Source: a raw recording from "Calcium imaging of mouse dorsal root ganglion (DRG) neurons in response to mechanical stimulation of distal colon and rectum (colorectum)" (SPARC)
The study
The authors image whole DRGs ex vivo, still connected to the colorectum, while stimulating the colorectum mechanically (distension, mucosal shear) and chemically, to characterise colorectal afferents and map where they lie.

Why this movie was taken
It is one of many recordings across ganglia and stimuli, not selected for its content and possibly uneventful. It shows the T13 DRG of mouse 20200907 (saline group). The file name indicates graded distension (steps from 15 to 60 mmHg); onset times are not recorded. "Lyr1" probably means a first focal layer, but this is not stated. VGLUT2 sensory neurons express GCaMP6f (brighter when calcium rises); widefield. Only a small share of a ganglion's neurons serve the colon. Left: fluorescence, reduced in size. Right: same field, aligned, showing local rise over baseline relative to surroundings (black none, white 6%), lightly smoothed; it hides field-wide changes, and focus shifts, movement or debris can light it up. Rings or crescents during shifts are probably dust. 175 frames, one in 7 of 1225, so brief events can be missed. No time stamps (complete recordings last about 30 to 35 s); scale unknown.

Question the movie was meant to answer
Do any neurons in this ganglion change their calcium signal during colorectal distension, and if so, which, when and how?

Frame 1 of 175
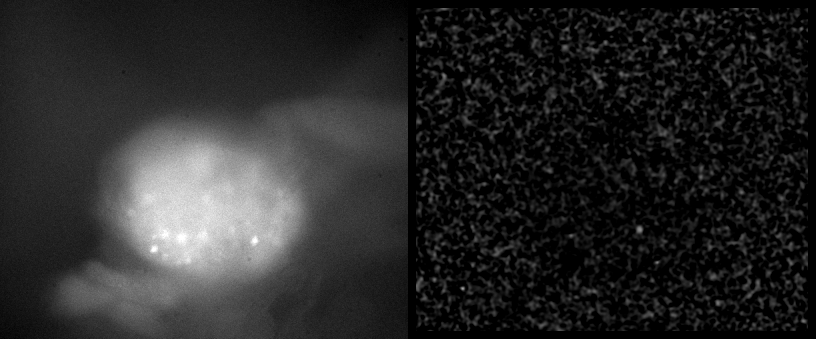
The T13 ganglion holds the cell bodies of sensory neurons whose axons run out to peripheral tissue, a few of them probably to the colorectum, and centrally to the spinal cord. It appears as a rounded, glowing mass, with paler strands leaving at two opposite ends that are probably its nerve and root. When the gut wall is stretched, mechanically gated channels in afferent endings depolarise them and spikes travel toward the cord. Spikes that invade the soma open voltage-gated calcium channels, and GCaMP6f brightens as calcium binds. Graded distension from 15 to 60 mmHg therefore asks which somata are recruited, and at what pressure; in other work, some colorectal afferents respond at low pressures and others only at noxious ones.

At this moment the ganglion looks mostly quiet. A cluster of bright somata lies along one margin, with another bright cell further along it, but they barely register in the change map, so their brightness probably reflects high resting calcium, strong expression or a position in focus, rather than a response. One small, dim soma near that isolated bright cell stands modestly above its baseline, perhaps from spontaneous firing or decay of earlier activity. A single frame cannot link it to distension, whose onset is unknown.

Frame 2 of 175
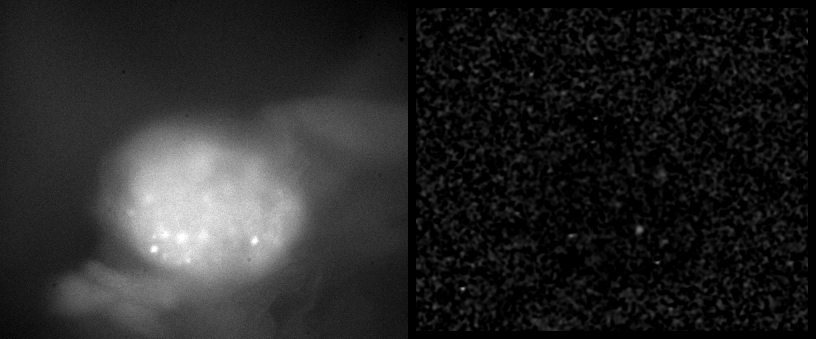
The ganglion remains mostly quiet, with no new soma clearly recruited. The small, dim soma near the isolated bright cell still stands above its baseline, at about the same strength or slightly less. Its persistence across two samples, about 0.2 s apart if the recording has the usual length, argues against random noise. It fits a soma whose calcium is still raised, since DRG cell bodies usually clear a calcium load over hundreds of milliseconds to seconds, but slow drift in focus or bleaching relative to its neighbours could look the same.

One bright cell in the marginal cluster carries a faint, elongated rise on the change map, as it did a sample earlier. Because it is narrow and steady, a slight displacement of a bright cell or of dust explains it at least as well as calcium entry. A broader, fainter patch farther inside the ganglion is also slightly raised, and may be an out-of-focus neuron. The other specks, including one over the pale strand outside the cell-body mass, are too small and faint to count as neurons responding. Nothing yet indicates that distension is driving afferents here.

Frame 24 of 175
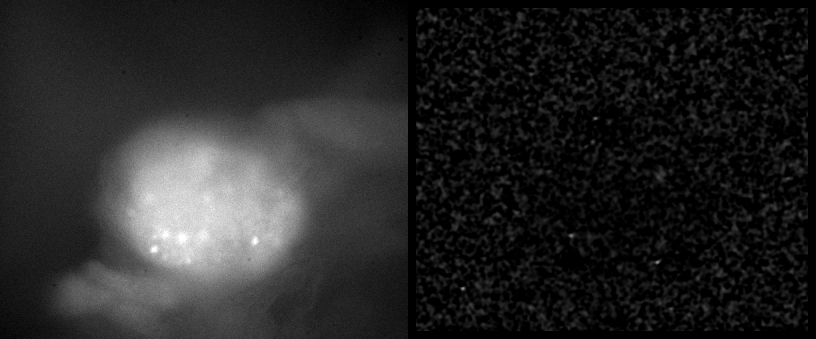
The small soma beside the isolated bright cell clears its calcium and returns to baseline. Its signal falls by about half in the first four samples (roughly 0.7 s, if the recording has the usual length), fades into the flicker by about frame 10, and leaves no trace from about frame 18, some 3 s in. This smooth, decelerating fall fits the tail of a calcium transient, with pumps and mitochondria clearing calcium as it unbinds from GCaMP6f, and makes slow focus drift or bleaching less likely. The soma also began to dim before the field first shifted noticeably, at about frame 8. Its onset was before or at the start of the recording, so it was probably spontaneous firing, but an early stimulus cannot be excluded.

A broader, fainter patch about the size of a soma, within the ganglion farther from the bright margin, stays slightly raised throughout without lasting growth. It may be a deeper neuron with modestly raised calcium, though uneven background could do the same. The streak on the marginal-cluster cell stays fixed and point-like, favouring an artefact over calcium entry. No new soma is recruited.

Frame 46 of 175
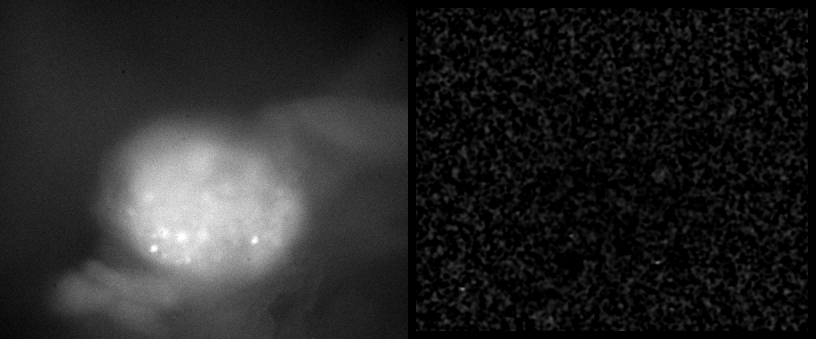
The ganglion stays quiet: over this stretch, roughly 4 s if the recording has the usual length, no soma shows a new calcium rise that stands clear of the background flicker. The small soma that had returned to baseline does not fire visibly again.

The streak on the marginal-cluster cell weakens, losing roughly a third of its strength by the end, and some tiny points over dark dust specks fade too. The field shifts once, abruptly, near frame 31 without lighting any soma. The shared fading suggests that changes in position or focus, rather than calcium entry, account for the streak. The broader patch farther inside the ganglion persists at close to its earlier strength and softens only in the last few samples, so it could be a deeper neuron or uneven background.

If distension has begun, it has not driven enough spiking in the visible somata to load them detectably with calcium. Equally, pressure may still be below threshold, or this focal layer may hold few colorectal neurons.

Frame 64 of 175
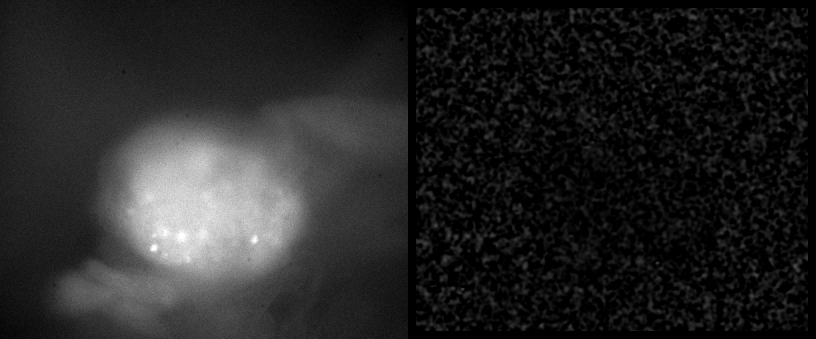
The ganglion remains quiet: over about another 3 to 4 s, if the recording has the usual length, no soma shows a calcium transient. The bright marginal cells and the isolated bright cell hold nearly steady, which again suggests their brightness reflects expression, focus or stable resting calcium rather than ongoing bursts.

Two slow changes occur. The broad, faint patch farther inside the ganglion sinks gradually through this stretch and is lost in the noise only near its end. Meanwhile an elongated patch along the margin beside the bright cluster begins to brighten from about frame 50. A deeper neuron slowly clearing calcium, and another slowly gaining it, could do this, but neither patch has an abrupt onset or a sharp soma outline, and the field creeps steadily over most of this stretch. Settling of tissue or focus is therefore at least as likely.

There is still no sign of distension-driven recruitment. Sparse spikes that add little somatic calcium, or responding cells outside this focal layer, would go unseen.

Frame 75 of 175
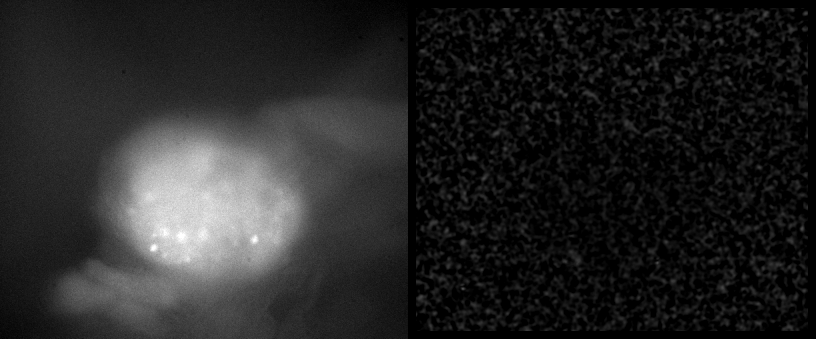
No soma shows a calcium transient here, over roughly another 2 s if the recording has the usual length, but one slow signal continues. The elongated patch along the margin beside the bright cluster keeps strengthening, irregularly, to about half a percent over baseline, and it now recurs in the same place from sample to sample. A deeper neuron gaining calcium gradually could look like this. However, the patch follows the ganglion's sloping rim rather than a round soma, and the field jumps near frames 65 and 72, so a slow change of position or focus is at least as likely. Other slightly stronger patches appear once and vanish, and are best read as noise. A faint flicker beside the isolated bright cell in the last samples is too weak to interpret.

The flicker is weakest over the cell-body mass, as expected where more light is collected, so a moderate rise in a well-focused soma should stand out there. That makes the silence somewhat more informative for surface cells, although out-of-focus glow from the thick ganglion would still dilute a deeper neuron's response. Whether the colorectum is being distended at this point remains unknown, so this is no evidence of insensitivity.

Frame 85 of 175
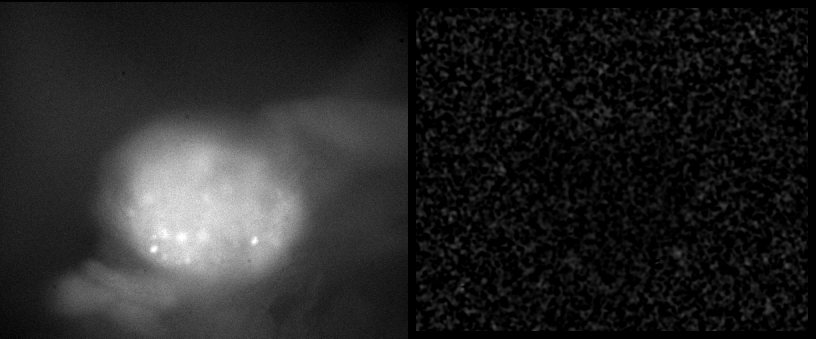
One neuron is starting to load with calcium. A faint, soma-sized signal emerges beside the isolated bright cell, on the side toward the ganglion's edge, at about frame 79 and strengthens through 85, so it has climbed for roughly 1.2 s if the recording has the usual length. This is not the dim soma that was active at the start: that one lies on the other side of the isolated cell, about four soma widths away, and stays at baseline.

The rise is small, roughly 1 to 1.5% at its centre, as a few spikes invading a soma, or a larger response diluted by out-of-focus glow, would produce. The bright marginal cells stay at baseline, so there is no broad recruitment. The field jumps back and forth several times between about frames 77 and 84, exactly while the signal starts, so movement has to be considered. The jumps are less than a tenth of the soma's width, though, and dust and tissue jump together, whereas the neuron's signal climbs and stays up. Calcium entry therefore explains it better, but without an onset time a link to distension is only a guess. The patch along the margin stays steady at about half a percent.

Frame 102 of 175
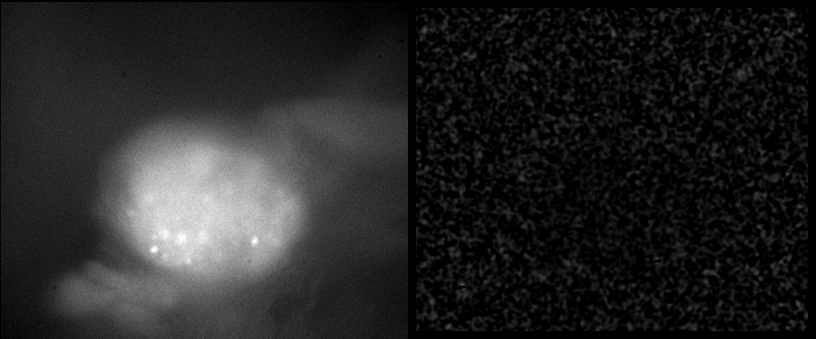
The faint candidate beside the isolated bright cell now behaves like a neuron with a real calcium transient. Its soma-sized signal strengthens to a peak at about frames 88 to 92, near 2% over baseline at its centre, then falls over the next 2 s or so (if the recording has the usual length), reaching its low point near frame 101. Even then it keeps roughly a third of its peak, barely above the flicker. This smooth rise and incomplete fall in one place fits a short train of spikes invading the soma and opening calcium channels, followed by clearance as firing slows, perhaps with a few spikes still arriving. A small lasting change in focus could also leave such a residue.

Slight movement lights a tiny streak over a nearby dust speck, but the neuron's signal is rounder, separate and already falling as the streak appears, so movement explains the transient poorly. The isolated bright cell and the marginal cluster show no transient, so this one is confined to one visible neuron. It could be a colorectal afferent responding to a pressure step, and its partial decline might then reflect adaptation, but spontaneous firing is equally possible without stimulus timing.

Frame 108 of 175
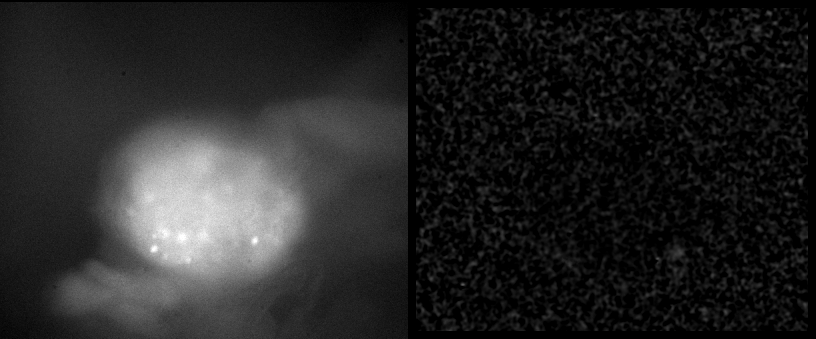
The neuron beside the isolated bright cell appears to be loading with calcium again. Its soma had lost about two thirds of its first signal by frame 101, staying just above the flicker. A rise then emerges in the same place from about frame 103 and strengthens through 108, still only about 1.5% over baseline at its centre. A second rise at one site, after a partial fall, fits renewed spiking in a cell that had cleared most of its first load, and makes chance noise less likely.

The onsets are roughly 4 to 5 s apart, if the recording has the usual length. An afferent driven by successive pressure steps or gut contractions could fire this way, but so could a spontaneously bursting neuron. In a similar mouse preparation, each pressure step was held for 5 s (PMC6513768), but whether that timing was used here is unknown. The faint patch along the ganglion's margin stays at its earlier level and a speck over nearby dust persists, so slight movement may contribute, although neither has the neuron's rounded, soma-sized shape. The bright marginal cells show no transient, and no other soma is clearly recruited.

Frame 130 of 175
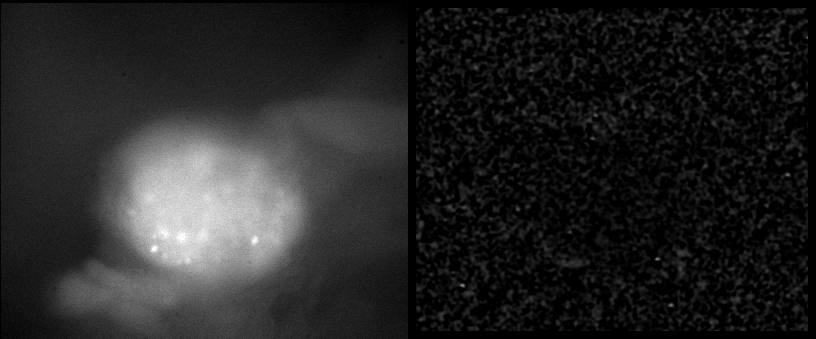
The neuron beside the isolated bright cell lets most of its second calcium load go: its soma-sized signal peaks at about frames 109 to 110, then breaks up and declines from 112 to about 115. At this size, that fits a few spikes followed by clearance, smaller and shorter than the first transient. If it is a colorectal afferent, it is not firing strongly enough during this stretch to hold somatic calcium up, as a sustained response to held pressure might.

From about 113 to 127 the ganglion's whole lower margin is faintly raised on the change map, as an arc running past the marginal cluster and past this neuron. Dust points strengthen at the same time. A rim lit along its length is what displacement of a sloping edge should look like, so the diffuse signal near the neuron in these samples, strongest around 121, is probably movement rather than spiking. At 130 a weak, more compact signal reappears at the neuron's own position, too faint and too close to the movement to call a new response. The bright marginal cells show no transient, leaving one plausible active neuron in this stretch, still without a proven link to distension.

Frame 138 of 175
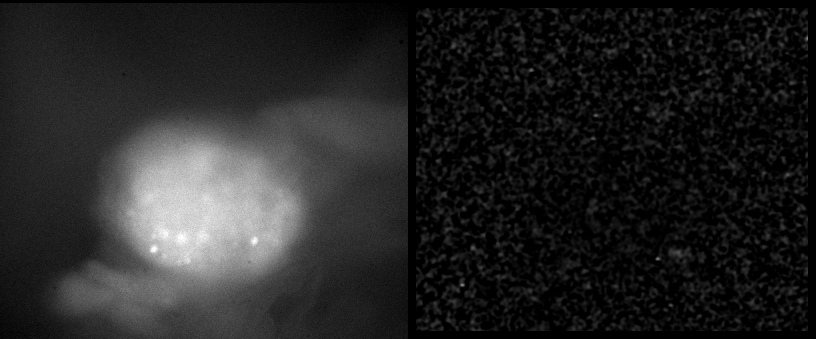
The neuron beside the isolated bright cell is probably loading with calcium a third time. A compact signal at its own site rises from about frame 130, stays near 1.5% over baseline at its centre with some unevenness through 137, and looks slightly weaker at 138. The flat streak along the marginal cluster fades while the neuron stays raised, and the rim-wide glow that accompanied the earlier shift has gone, so displacement alone explains the signal poorly, though specks over probable dust persist.

Holding calcium up for more than a second, if the recording has the usual length, suggests that a few spikes keep arriving as pumps clear the load. The three onsets fall at quite even spacing, very roughly 4 to 5 s apart. Intrinsic bursting, gut contractions or repeated pressure changes could each do this; in a similar preparation pressure steps lasted 5 s (PMC6513768), but the timing used here is unknown. Slight movement near each rise leaves a mechanical contribution possible. No second soma joins, so any recruitment is still limited to one visible cell.

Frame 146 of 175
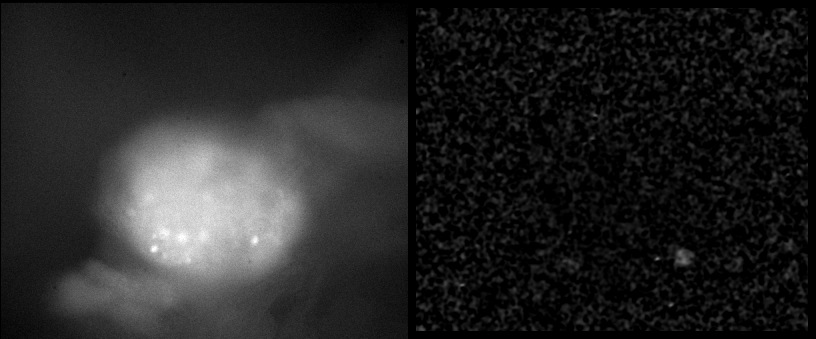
A stronger calcium rise begins beside the isolated bright cell, and it probably comes mainly from a second neuron that overlaps the first. The third rise fades toward the flicker by frames 139 to 140. From 141 a rounded signal climbs quickly, is clear by 142 to 143, and reaches 2 to 3% over baseline by 146 to 147. Its footprint is about one and a half times as wide as that of the earlier rises, and its centre lies about half a soma width farther toward the ganglion's edge. The part that was dark during those rises changes most, while the earlier spot returns only to about its former peak. A larger soma partly under or over the small one explains this best, although one cell brightening more fully cannot be excluded. The climb over about a second, if the recording has the usual length, suggests that spikes bring calcium in faster than pumps remove it.

Movement explains this poorly, because the specks over probable dust stay steady while the soma fills. The small soma that was raised at the start of the recording, on the other side of the isolated cell, also lifts weakly from about 143. Stronger drive from a pressure step could recruit several neurons together, but spontaneous activity remains possible. The patch along the marginal cluster is unchanged.

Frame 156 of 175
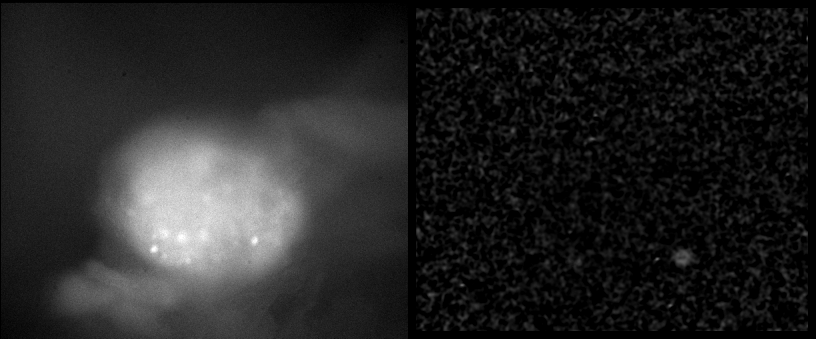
The larger soma beside the isolated bright cell now holds its calcium up instead of clearing it. Its rounded signal stays well above the flicker from frame 146 through 156, easing only slightly to just under 2% over baseline. Counted from about frame 141, this rise has lasted close to 3 s, if the recording has the usual length. DRG somata expressing GCaMP6f can clear single-spike signals fast enough to resolve firing up to about 4 Hz (PMC6513768), so slow clearance alone is an unlikely explanation. Spikes are probably still arriving, with calcium entry and removal near balance. That fits a slowly adapting afferent under held pressure, but a longer spontaneous burst would look the same. The smaller, earlier-active soma overlaps it, so the two contributions cannot be separated fully.

The specks over probable dust flicker independently of the soma, which again argues against movement. The small soma on the other side of the isolated cell, raised at the start of the recording, stays weakly raised too, at around half a percent to 1%, strongest near 153 to 154. It is faint in any one sample but recurs at exactly the old position, so a further active neuron is likely. The patch along the marginal cluster neither grows nor fades.

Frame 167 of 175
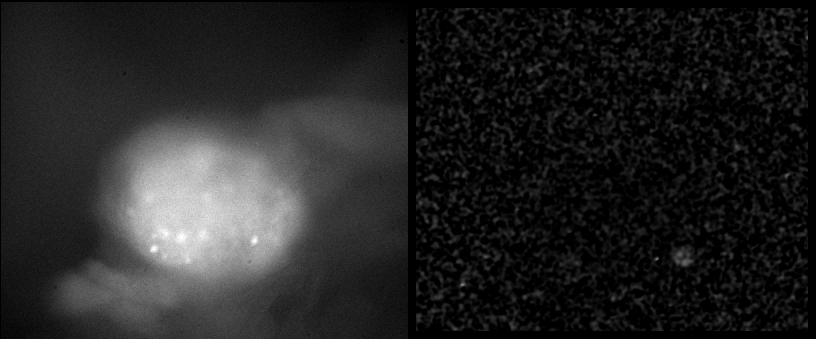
The larger soma beside the isolated bright cell is still holding its calcium up. It stays above the flicker in every sample, looks slightly stronger around frames 158 to 165, then eases by 167 without returning to baseline. Counted from about frame 141, the rise has now lasted roughly 5 s, if the recording has the usual length, far longer than the transients of the smaller soma it overlaps. Continued spiking that replaces calcium as pumps remove it remains the best explanation, with the small ups and downs perhaps reflecting uneven firing or the smaller neighbour adding to the signal. The cell lies near the ganglion's sloping edge, where slow displacement could add signal, but a shift should light a strip along the margin, as it did earlier, rather than one round soma.

The small soma that was active at the start dips near 158, then is weakly raised again from about 160 to 166. Its rise and fall at a fixed, soma-sized spot make it a real if faint participant. The patch beside the marginal cluster stays at the level it has kept since about frame 77, so it is no response to whatever drives these cells. The bright marginal cells show no transient, so there is still no broad recruitment.

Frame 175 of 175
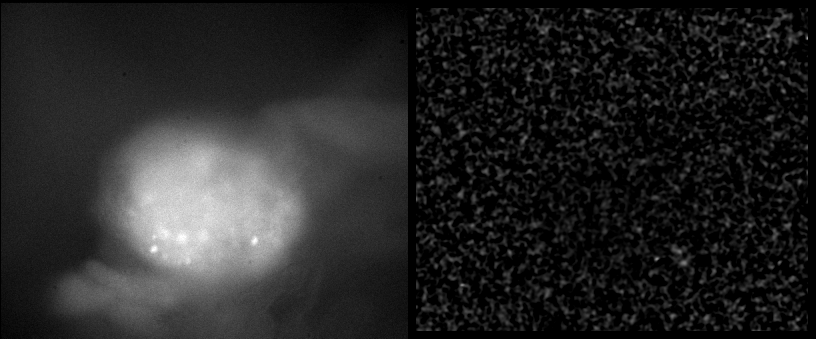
The larger soma beside the isolated bright cell lets part of its calcium go as the recording ends. Its signal drops by about a third between frames 165 and 170, then levels off at a little over 1% and becomes patchier, still visible at 175. Such a partial fall fits spiking that slows to a lower rate, so that pumps first outpace calcium entry and then meet it again. Flicker rises across the whole field in the last frame, probably from processing at the recording's end, so the final breakup is not reliable. The long rise lasted about 6 s, if the recording has the usual length, and a full return to baseline was not captured.

The small soma on the other side of the isolated cell falls to baseline from about 168 to 171, then rises again to about 1% or more from 172 to the end. The patch beside the marginal cluster stays unchanged until the last, noisy sample. Overall, a small soma shows repeated transients, a larger one overlapping it then holds a sustained rise, and a third is active at the start and weakly again near the end, while the bright marginal cells show none. Slowly adapting colorectal afferents recruited by increasing pressure could behave this way, but without stimulus timing, spontaneous bursting remains possible.

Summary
VGLUT2 sensory neurons in the T13 ganglion can report gut stretch when spikes from their peripheral endings invade the soma and open calcium channels, which brightens GCaMP6f. Times assume a recording of 30 to 35 s. One small soma was raised at the start, lost half its signal in under a second and was back at baseline by about 3 s. The ganglion then showed no transient until about 14 to 16 s. A different small soma, on the other side of the isolated bright cell and toward the ganglion's edge, then rose three times, beginning near frames 79, 104 and 130, about 4 to 5 s apart, and cleared only part of each load. From frame 141 (24 to 28 s) a larger footprint overlapping that cell, with a different centre, held a rise of about 2 to 3% for some 6 s, falling by a third near the end. It is probably another neuron, in which spikes kept arriving as pumps cleared calcium. The first soma rose weakly again over frames 143 to 167 and 172 to 175. The bright marginal cells showed no transients.

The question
Partly. Probably three neurons change their calcium: the early soma, the small soma on the edge side of the isolated bright cell, and a larger one overlapping it. Two rather than one at that last site is an inference from size and position. All responses are small. The movie cannot show that distension caused any of this, because pressure timing is unknown. Even spacing and a late, stronger rise suit stepped pressure, which in a similar preparation was held for 5 s at each of four levels (PMC6513768), but spontaneous bursting remains possible. Field jumps coincide with the first onset, though not with the sustained rise. In the recording of this ganglion labelled Lyr2, two somata at other positions rise while this site stays flat, so sparse activity is not peculiar to this layer. Quiet cells may be deep, unstimulated or not colorectal.

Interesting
First, activity at one site moves from three evenly spaced transients to a sustained rise with a wider footprint. This could mean a second, higher-threshold afferent recruited at higher pressure beside a rapidly adapting one, or independent spontaneous firing. I am fairly sure of the pattern and of the change in footprint, less sure of two cells, and unsure of the cause. Synchronised pressure records, repeated steps, optical sectioning and a no-distension control would test it.

Second, the early soma rises again within a few samples of the sustained rise, though it dips and recovers differently. Shared input, or coupling through satellite glia, might link them, but confidence is low: such coupling is reported mainly to increase after colonic inflammation or obstruction (PMC4602093), and this mouse was in the saline group. Full-rate traces tested for correlation, then gap-junction block, would help. The faint patch along the marginal cluster is a separate matter. It builds slowly over frames 50 to 77 and then stays flat, so drift of tissue or focus explains it at least as well as calcium.

Third, the brightest somata never respond, while the active neurons are inconspicuous at rest. Bright cells might have high resting calcium, from injury for example, or simply high expression. Their silence is fairly certain, its meaning is not. Depolarising them with potassium, and retrograde tracing from the colorectum, would separate unhealthy cells from healthy ones serving other targets.

